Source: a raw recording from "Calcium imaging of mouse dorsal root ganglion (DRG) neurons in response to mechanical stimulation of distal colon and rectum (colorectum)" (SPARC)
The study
The authors keep mouse dorsal root ganglia (DRG) connected to the colorectum ex vivo, in warm Krebs solution, and image sensory neurons while applying mechanical or chemical stimuli to the gut, to characterize colorectal afferents and map them across ganglia.

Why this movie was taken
It is one of many routine recordings, not selected for its content. It shows the L1 DRG of mouse 20201006 (saline group; sex and age not given). VGLUT2 neurons express the calcium sensor GCaMP6f (brighter when calcium rises); only a small share of a ganglion's neurons serve the colon. By its file name, the stimulus is graded colorectal distension (steps from 15 to 60 mmHg); onset times are not recorded. "Lyr1" may mean a focal layer (unsure). Left: widefield fluorescence, reduced in size. Right: the same field, aligned, showing local rise over baseline relative to surroundings (black none, white 6%), lightly smoothed; changes shared by the whole field are hidden, and focus shifts, movement or debris can also light it up. One frame in 7 of 1225 was kept (175), so brief events can be missed. No time stamps; frame rate and scale unknown.

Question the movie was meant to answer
Do any neurons in this ganglion change calcium during colorectal distension, and if so where and when?

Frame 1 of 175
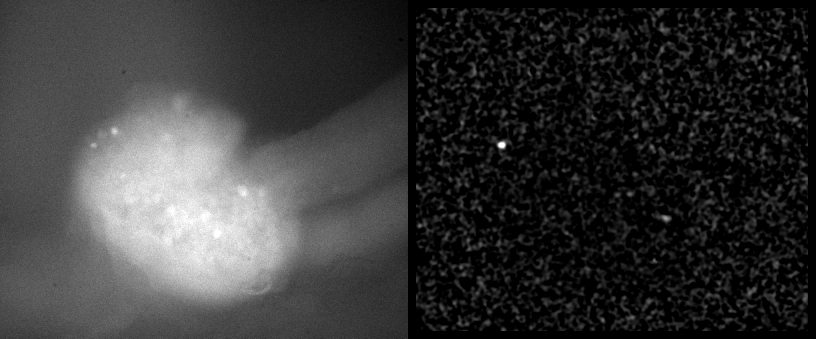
This L1 dorsal root ganglion holds the cell bodies of sensory neurons, packed into the bright oval mass, and their axons leave in the two paler trunks running from one side. Each neuron sends one branch to its target and another toward the spinal cord. The few that serve the colon have stretch-sensitive endings in the gut wall. Distension should open mechanically gated channels there, and spikes travelling to the soma should open voltage-gated calcium channels, so GCaMP6f in VGLUT2 neurons would brighten. Graded pressure can then show which cells respond, and whether they need low or noxious pressures.

At the start most of the ganglion is quiet: its overall glow, which is probably resting GCaMP6f plus out-of-focus light and tissue autofluorescence, shows almost no local rise. Brighter somata scattered through it probably carry more sensor or more resting calcium, which does not by itself mean they are firing. One small cell at the margin far from the trunks is already above its baseline, and a fainter rise lies near where the trunks join. The marginal cell may be spontaneously active, or already driven if pressure is on; stimulus timing is unknown, and a single frame cannot exclude a focus shift.

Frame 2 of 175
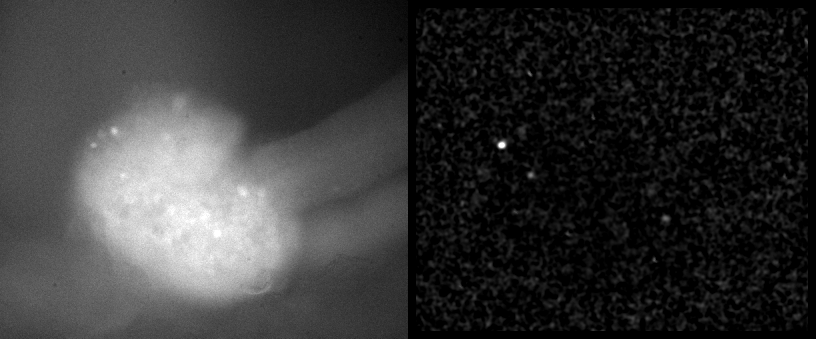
The marginal neuron still holds its calcium up: its GCaMP6f signal is at the top of the display seven raw frames later. A second bright small cell beside it shows at most a faint rise, which weakens the focus-shift explanation left open earlier, since movement should usually affect both. The hold does not yet prove continued firing. Recordings of this series last about 30 to 35 s, so the two frames are probably only some 0.2 s apart, whereas GCaMP6f in DRG somata usually takes 1 to 2 s to return to baseline after a spike (PMC6513768). One recent burst would look the same; only a longer hold will show repeated spiking.

A small soma further into the ganglion, toward its centre from the marginal cell, now shows a weak rise that was not evident before. It may be starting to respond, but one faint frame is not yet a response. The weak signal near the trunks persists, and the rest of the ganglion stays quiet. Nothing here yet ties this sparse activity to distension.

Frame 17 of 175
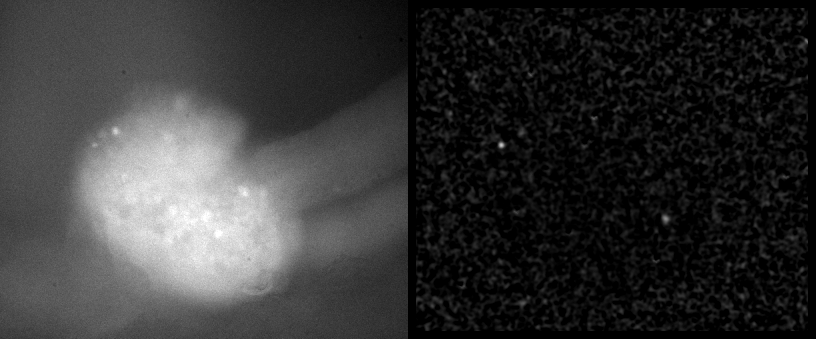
Three neurons lose calcium almost together after a period of sustained elevation. The marginal cell stays at the top of the display until about frame 12, long enough to need repeated spikes, then falls to about half by 16 and is still clearly raised at 17. The inner soma, which I thought might be starting to respond, does so: it fluctuates at a moderate level, peaks at frame 11, falls over 13 to 16 and is near background at 17. The cell near the trunks is strongest at 7 to 9, drops at 14 to 15 and has partly recovered by 17.

Calcium is probably being pumped out and sequestered faster than spikes now admit it. A shared fall within about a second could mean these cells lost a common drive, or that spontaneous firing in each slowed by coincidence. The marginal and inner somata also dim in the direct fluorescence, which favours real calcium decline. The whole ganglion moves very slightly at about frame 9 and stays there, perhaps because the gut pulls on its nerve, so a small focus change remains possible. If that movement marks rising pressure, these cells fall after it begins rather than being excited. No newly recruited neuron is evident.

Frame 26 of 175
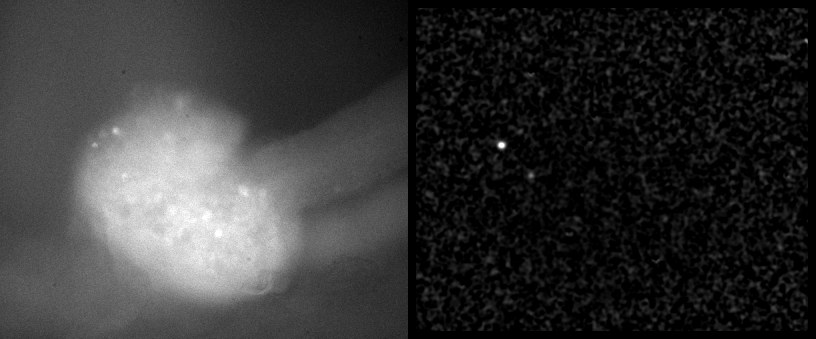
The marginal neuron is taking up calcium again: its GCaMP6f signal climbs clearly by frame 19, returns near the top of the display soon after and stays there. The inner soma follows, faint at frame 20 to 21 and strongest at frame 26, and both cells also look brighter in the direct fluorescence. Their earlier decline was therefore a pause rather than the end of activity, and spikes are probably admitting calcium faster than pumps remove it.

The cell near the trunks does the opposite, peaking weakly around frame 21 and fading to near background by frame 26. This weakens my suggestion that all three cells had lost a common drive. The marginal and inner neurons may share an input, such as a pressure step, or may fire spontaneously in bouts. A slight local tilt of the tissue could also pair them, although the marginal cell's bright neighbour still shows no rise. No other neuron is clearly recruited, and the link to distension remains unproven.

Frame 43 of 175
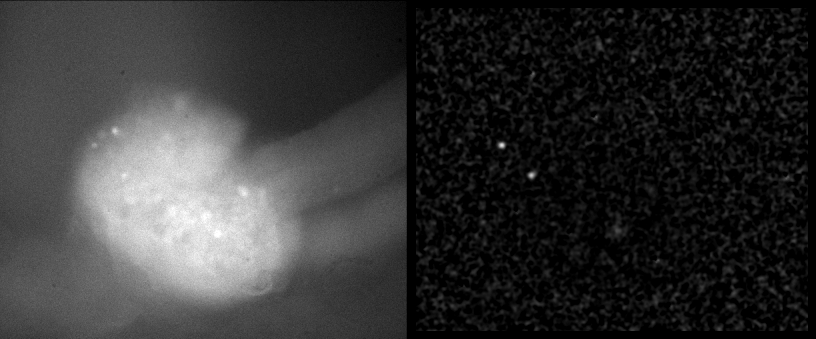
The marginal and inner neurons now follow separate calcium time courses, which weakens my suggestion of a shared input. The marginal soma holds its GCaMP6f signal near the top of the display until frame 40, then drops clearly by 43 and also dims in the direct fluorescence. The inner soma lapses around frames 28 to 32, returns by 35, peaks at 41 and stays high at 43 as its partner falls. Separate bouts of firing, probably spontaneous, explain this more easily than one local tilt.

The same small cell near the trunks seen earlier rises again at 33 to 38 and is weak by 40. A fainter, broader rise beside a bright soma deeper in the ganglion begins at about 34 and persists to 43. It starts before any new movement, so an out-of-focus neuron is more likely than displacement of that soma.

The ganglion itself offers a hint of the stimulus. The slight displacement that began at about frame 9 ended at 32, and a larger one in a similar direction begins at 40. Such on and off movement could be the gut tugging its nerve as pressure steps on and off, although a spontaneous gut contraction could do the same. If it marks pressure, the marginal neuron falls just after an onset, while the inner neuron and the trunk-side cell rose between steps.

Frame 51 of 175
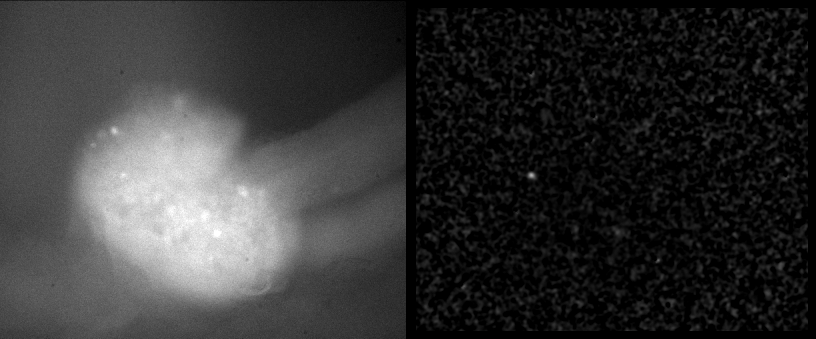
The marginal neuron finally ends its long bout of raised calcium. Its GCaMP6f signal partly recovers at 45 to 46 after the earlier dip, falls from 47 and is close to background at 50 to 51, for the first time in the frames followed so far. A fall over about 28 raw frames, roughly a second if this recording lasts as long as others in the series, matches the 1 to 2 s that GCaMP6f usually takes to return to baseline in DRG somata (PMC6513768), so spiking probably stopped or became very sparse near frame 46.

The inner neuron instead dips sharply between 44 and 46, then refills by 50 and stays raised at 51. It dips while the marginal cell is still raised and recovers while that cell falls, which further supports separate bouts over a shared drive. The ganglion keeps its displaced position throughout. If that position reports a held pressure, one cell falls silent and the other pauses and resumes under the same load, which is not how a stretch-driven afferent should behave unless it adapts strongly. Spontaneous firing is more likely.

The broad rise deeper in the ganglion is strongest at 46 to 48 and has more than halved by 51. Its rise and fall while the tissue holds still favour a transient in an out-of-focus neuron. No other neuron is clearly recruited.

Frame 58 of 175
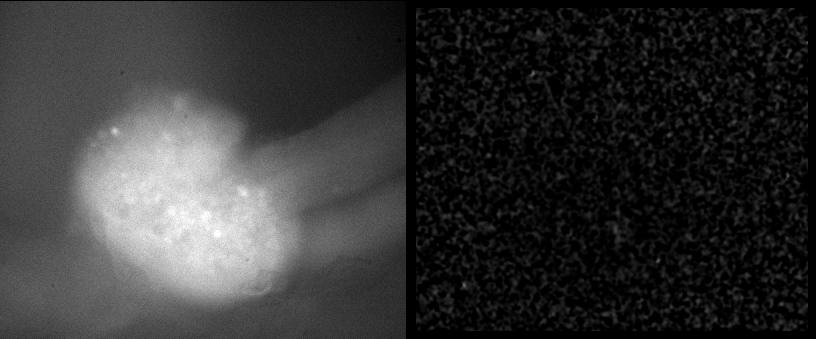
The inner neuron now ends its bout, leaving both of the most active cells seen so far near baseline. Its GCaMP6f signal falls from frame 51 to 53, where it is about half as strong, partly recovers at 54 to 55 and reaches background at 57 to 58. The soma also fades in the direct fluorescence while the bright neighbour of the marginal cell persists, which favours a real loss of calcium over a focus change. The short rebound is probably a last, weaker burst of spikes, after which pumps and buffers clear calcium faster than it enters.

The marginal neuron stays quiet, so the two cells stop in succession rather than together. The ganglion still holds the position it took at about frame 40, so nothing suggests that a pressure release silenced them; independent spontaneous bouts fit better. The broad deeper rise does not vanish but lingers weakly through these frames without a clear soma outline, as expected of a neuron out of focus. A faint spot also appears near the trunks at 55 to 57, too weak to call a response. No neuron is clearly recruited.

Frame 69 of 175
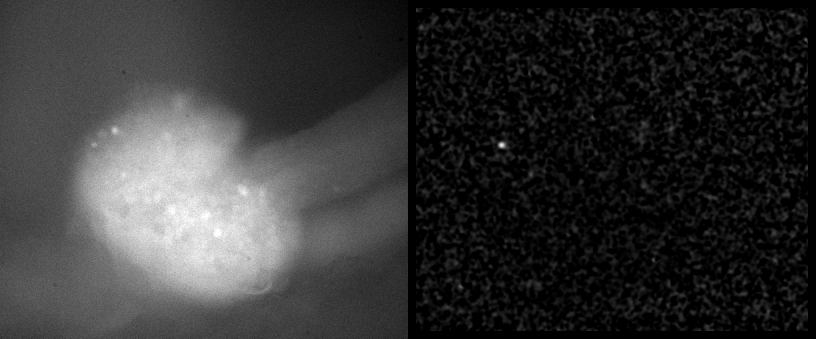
The marginal neuron starts a new bout of calcium entry after about 12 silent kept frames, roughly 2.5 s if the recording lasts 30 to 35 s. Its GCaMP6f signal is at background through frame 62, first rises at 63 to 64, is clear at 65 and near the top of the display at 67 to 68. The soma also stands out again in the direct fluorescence, while its bright neighbour stays unchanged, so a local focus shift is unlikely. The climb over several frames, then hold, suggests repeated spikes adding calcium faster than pumps clear it, rather than one brief discharge.

The ganglion snaps back at frame 65 to the position it held before frame 40, having stayed displaced for about 25 kept frames. If displacement marks pressure, the neuron starts firing around a release, not an onset, so a new pressure step does not explain this bout. The inner neuron does not clearly join in: its soma shows only a faint trace. The deeper broad rise has faded. One cell repeatedly switching between long active and silent periods fits spontaneous bursting.

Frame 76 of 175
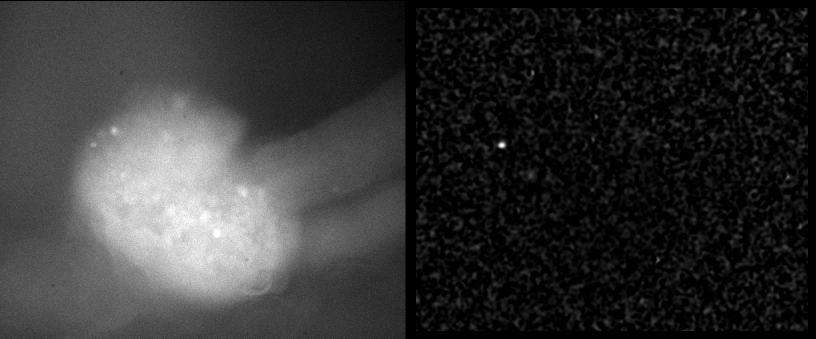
The marginal neuron keeps its calcium high throughout this interval. GCaMP6f stays near the top of the display from frame 69 to 76, so entry is probably still matching clearance through continued firing. The inner neuron briefly joins it: its soma shows only a trace at 69 to 71, rises weakly but distinctly at 73 to 75, and is fading by 76. That small rise probably reflects a few spikes rather than a sustained bout like its earlier ones.

The ganglion is displaced again from frame 73. Its displacements have now begun at about frames 9, 40 and 73, nearly evenly spaced, and each is larger than the last. That regularity suggests computer-timed pressure steps of increasing size transmitted along the gut and nerve, which in this group's earlier protocol lasted 5 s each (PMC6513768), rather than irregular gut contractions. The inner cell's rise coincides with this third onset and could be a brief response, but it was already climbing at 72 and no comparable rise marked the earlier onsets. The marginal cell was already active before the step.

A faint rise deep in the ganglion, clearest at 70 to 72, is fading by 74; it precedes the movement and is too weak to count as a response.

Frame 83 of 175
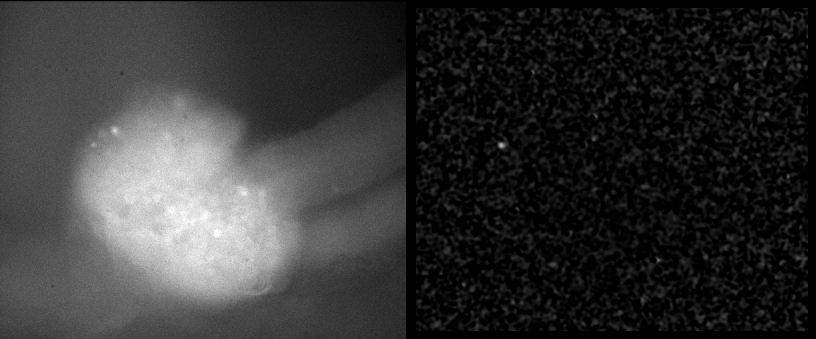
The marginal neuron's calcium no longer holds steady but starts to fluctuate. GCaMP6f stays near the top of the display through frame 77, is weaker at 78 and 79, is back near the top by 81 and has fallen again at 83, when the soma is also less distinct in the direct fluorescence while its bright neighbour stays the same. Calcium therefore does not simply decay after one discharge: renewed entry must lift it between the two dips. Probably the cell fires in clusters of spikes, with pumps and buffers lowering calcium whenever firing slows. Whether the last fall ends this bout cannot yet be told.

The inner neuron has returned to background and does not rejoin when its partner rebounds, which further weakens a strong shared input. Thin slivers near the ganglion's edge beside the trunks have no soma shape and probably reflect slight movement. No other neuron is recruited, so one cell's fluctuating activity still cannot be assigned to distension.

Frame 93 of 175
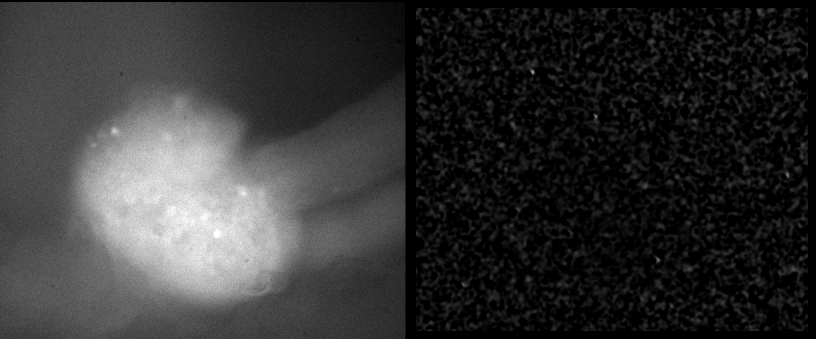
The marginal neuron's long calcium elevation has broken up into a short, weaker episode. Its GCaMP6f signal is almost lost at frames 85 to 86, so the fall seen at 83 did end that bout. A weak rise then appears at 87 to 88, is clearest at 90 to 91 and is only a trace by 92 to 93. Pumps probably clear calcium during the silence, and a few later spikes briefly refill the soma without keeping pace with removal.

A small spot beside the bright soma near the trunks, faintly raised from about 84, becomes clear at 88 to 90 and dims without disappearing by 93. It is a different neuron from the trunk-side cell active early in the movie, several soma widths away. Its near-coincidence with the marginal cell could reflect a brief shared drive or chance. The ganglion holds its displaced position throughout, so neither rise marks a pressure step, and movement does not readily explain them. The inner neuron shows no distinct rise, and the rest of the ganglion stays quiet, so nothing ties this activity to distension.

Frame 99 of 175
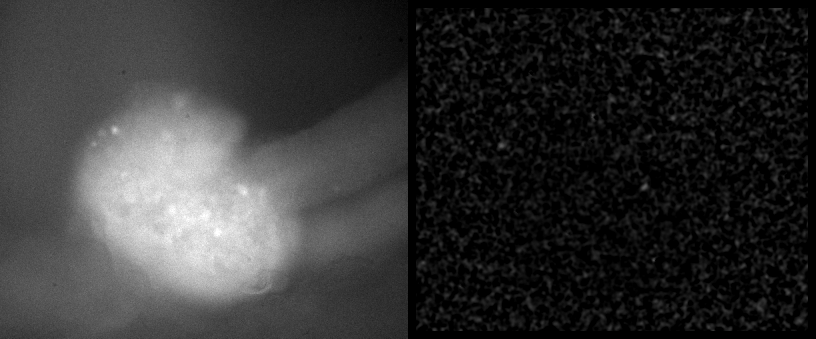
The second trunk-side cell, beside the bright soma, holds its calcium up while the marginal neuron manages only brief, weak refills. Its GCaMP6f signal is modest at frame 93, strengthens through 94 to 96 and stays raised to 99, so calcium entry probably outpaces clearance through low-rate firing. Its soma region also brightens in the direct fluorescence.

The ganglion returns at frame 98 to its undisplaced position, about 25 kept frames after it moved, as it did after the previous displacement. The second trunk-side cell keeps its level across that return, which makes movement a weak explanation and also means that its firing does not depend on the presumed pressure. The marginal neuron rises weakly at 94 to 95, is at background at 97 to 98 and shows a faint return at 99, just after the tissue relaxes. These small transients fit occasional short spike clusters rather than its earlier long bouts. The two cells are active together only in part, so a shared drive gains little support. The inner neuron and the rest of the ganglion stay quiet, and nothing identifies a distension response.

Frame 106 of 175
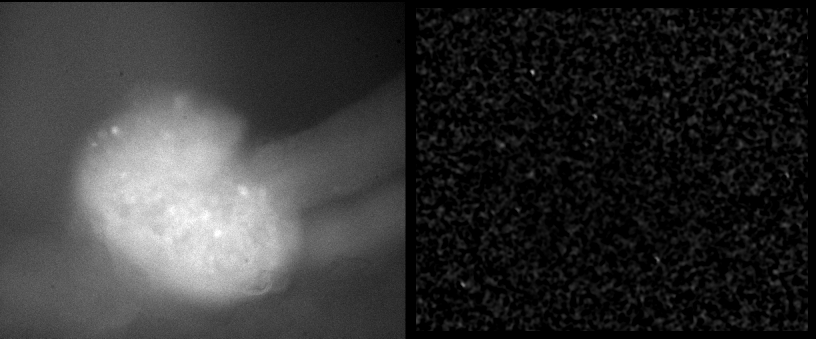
The marginal neuron fires one more short bout, then fades at nearly the same time as the second trunk-side cell. Its GCaMP6f signal is clear at frames 100 to 101 and only faint by 103 to 104, so calcium entered briefly and was cleared within about a second. The trunk-side cell, raised since the late 80s, declines from 102 and is near background at 106. Their rises began at different times, so separately timed spontaneous activity with a coincident end fits as well as a common influence. Both were firing while the ganglion lay in its undisplaced position, which makes pressure an unlikely driver of either.

A fourth displacement, the largest so far, begins at 105, about 32 kept frames after the third, which strengthens the reading of regular, increasing pressure steps. Both cells were already falling before it. At 105 to 106 the marginal soma shows only a faint return and the inner soma an equally faint rise that was already present at 102 to 104, too weak to call bouts. The new points at 106 sit on dark specks, several outside the ganglion, so they come from movement rather than recruited neurons. No response to this step is yet evident.

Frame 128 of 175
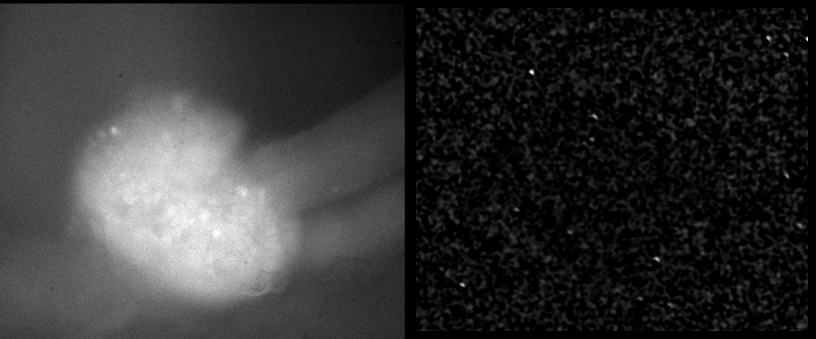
No neuron follows the presumed highest pressure step. The ganglion stays displaced, further than before, from about frame 105 to 128, as a held top pressure should look if the movement reports distension, yet most of it remains quiet. The marginal neuron manages one brief calcium entry and then falls silent: its GCaMP6f signal is absent at frame 110, rises at 113, peaks at 114, is fading at 117 and is at background from 120 to 128. A short cluster of spikes probably admitted calcium that pumps then cleared. It comes more than a second after the displacement begins and fades while the displacement persists, so it could be a brief, late response, but the cell showed similar short bouts without a step.

The inner neuron's faint rise is gone by 110 and neither trunk-side cell seen so far shows a distinct rise. The sharp points that stay lit throughout, several outside the ganglion on dark specks, come from the sustained tissue shift rather than recruited neurons. One isolated transient without a partner gives no sign of a shared distension response.

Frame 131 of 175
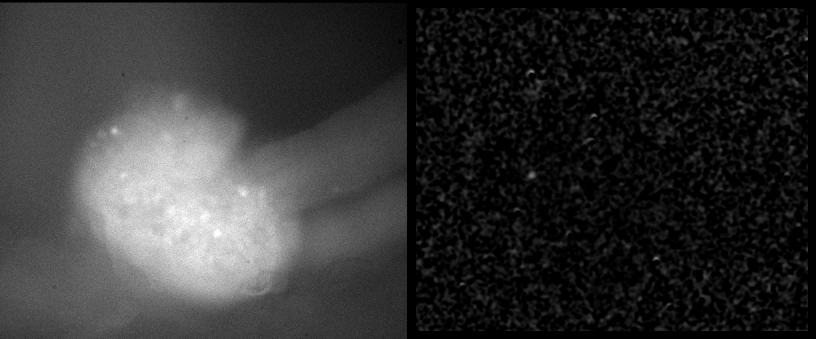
The inner neuron, without a distinct rise since frames 73 to 75, probably begins a new calcium entry. Its soma shows a trace at 127 to 129, then a distinct round GCaMP6f rise at 130 that is stronger at 131, and it also stands out a little better in the direct fluorescence. A few spikes are probably admitting calcium faster than pumps remove it; whether this grows into a sustained bout cannot yet be told.

The tissue springs most of the way back toward its earlier position at 130, about 25 kept frames after it moved, as the false points on dark specks fade. Movement could therefore contribute. However, this signal strengthens while those weaken, and the bright neighbour of the marginal cell shows no rise, which favours real calcium entry. If the return marks the end of the pressure step, the neuron rises at a release rather than under load, which argues against a stretch-evoked response. The marginal neuron stays silent. One cell reactivating alone fits its own bout of spontaneous firing better than a shared drive.

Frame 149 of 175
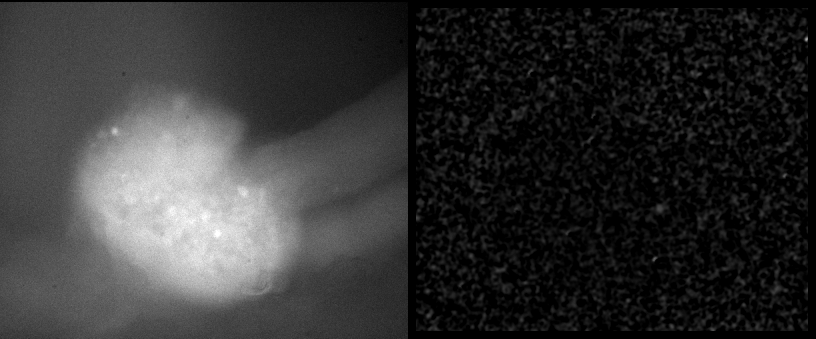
The inner neuron's new calcium entry proves brief: its GCaMP6f rise is strongest at 131 to 132, weak by 134 and gone by 139, with one faint return at 143 to 145. Short clusters of spikes probably admitted calcium that pumps and buffers then removed. The main rise coincided with the tissue springing back, so a movement contribution is hard to exclude.

Near the trunks, a third small cell slowly gains calcium. Its spot lies next to the trunk-side cell active early in the movie but is centred more than a soma width away, and it is distinct from the later one beside the bright soma. It climbs gradually from the early 130s, is clearest at 140 and stays weakly raised to 149. Its persistence, with little tissue movement, suggests low-rate firing in a partly out-of-focus neuron. A fainter, diffuse patch deeper in the ganglion at 138 to 140 is too weak to interpret.

The marginal neuron stays silent, as it has since its transient at 113 to 117. The tissue does not make another sustained displacement, so this slow rise has no step to follow, and no shared recruitment suggests a distension response.

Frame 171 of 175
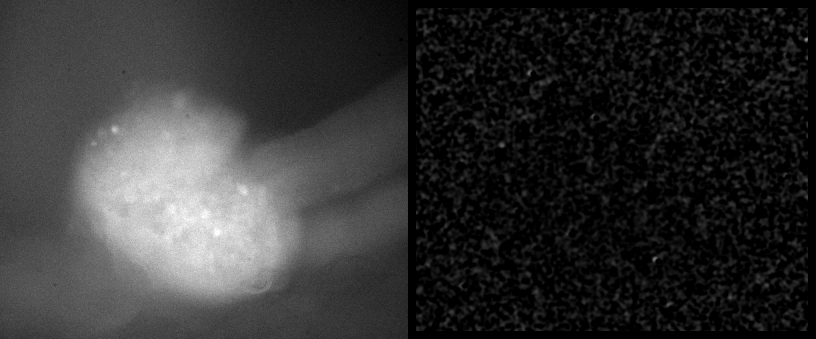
The marginal neuron reactivates after about 45 kept frames (some 315 raw ones, roughly 9 s) without a distinct rise. Its GCaMP6f signal is at background through frame 161, climbs from 162 to near the top of the display at 164 to 167, and is only weakly raised at 171. The soma also reappears in the direct fluorescence beside its unchanged bright neighbour, which favours real calcium entry over a focus shift. A burst of spikes probably loaded the soma quickly, and pumps and buffers are now clearing it. This strong transient shows that the cell had not run down, so its long silence was not a lasting decline.

The third trunk-side cell continues its slow rise to a clear, compact peak at about 157 to 162, also seen in the direct fluorescence, then fades as the marginal neuron rises. That opposite timing argues against a strong shared drive. The inner neuron stays quiet.

The ganglion makes no new sustained displacement here, unlike its four earlier ones. If those mark the pressure steps, the marginal burst comes more than 30 kept frames after the last one ended. Spontaneous bursting is therefore much likelier than a distension response.

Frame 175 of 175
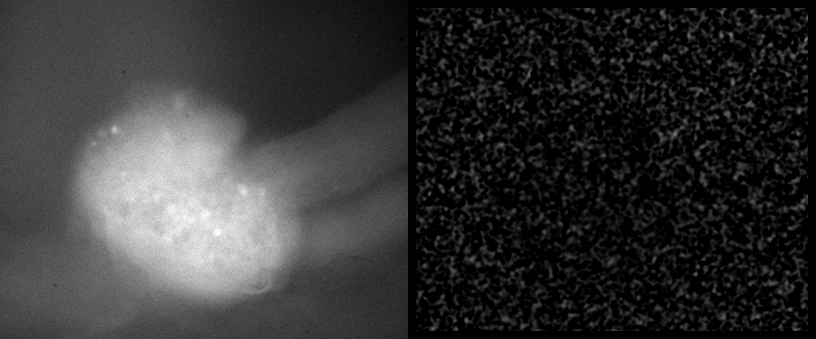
The marginal neuron finishes clearing its last calcium load, and the ganglion ends nearly quiet. Its GCaMP6f signal, already weak at frame 171, is at background by 173 to 174. A faint trace at 175 cannot be told from the stronger speckle of that last frame, which extends outside the tissue. Spiking has probably stopped or become too sparse to offset pumps and buffers. The inner neuron shows no distinct rise.

Over the whole recording, two small neurons changed calcium clearly and repeatedly, and three others on the trunk side did so more weakly, one after another. Their bouts differed in length and mostly in timing. Meanwhile the ganglion was displaced four times at nearly regular intervals, each time further, which probably records the four pressure steps. No neuron rose with these displacements consistently: the marginal cell fired before the first, fell silent during the second, and burst again long after the last. That pattern fits spontaneous firing better than a response to graded pressure. Responses out of focus or too weak for this display could still be missed, and an undriven neuron is not thereby excluded as a colonic afferent.

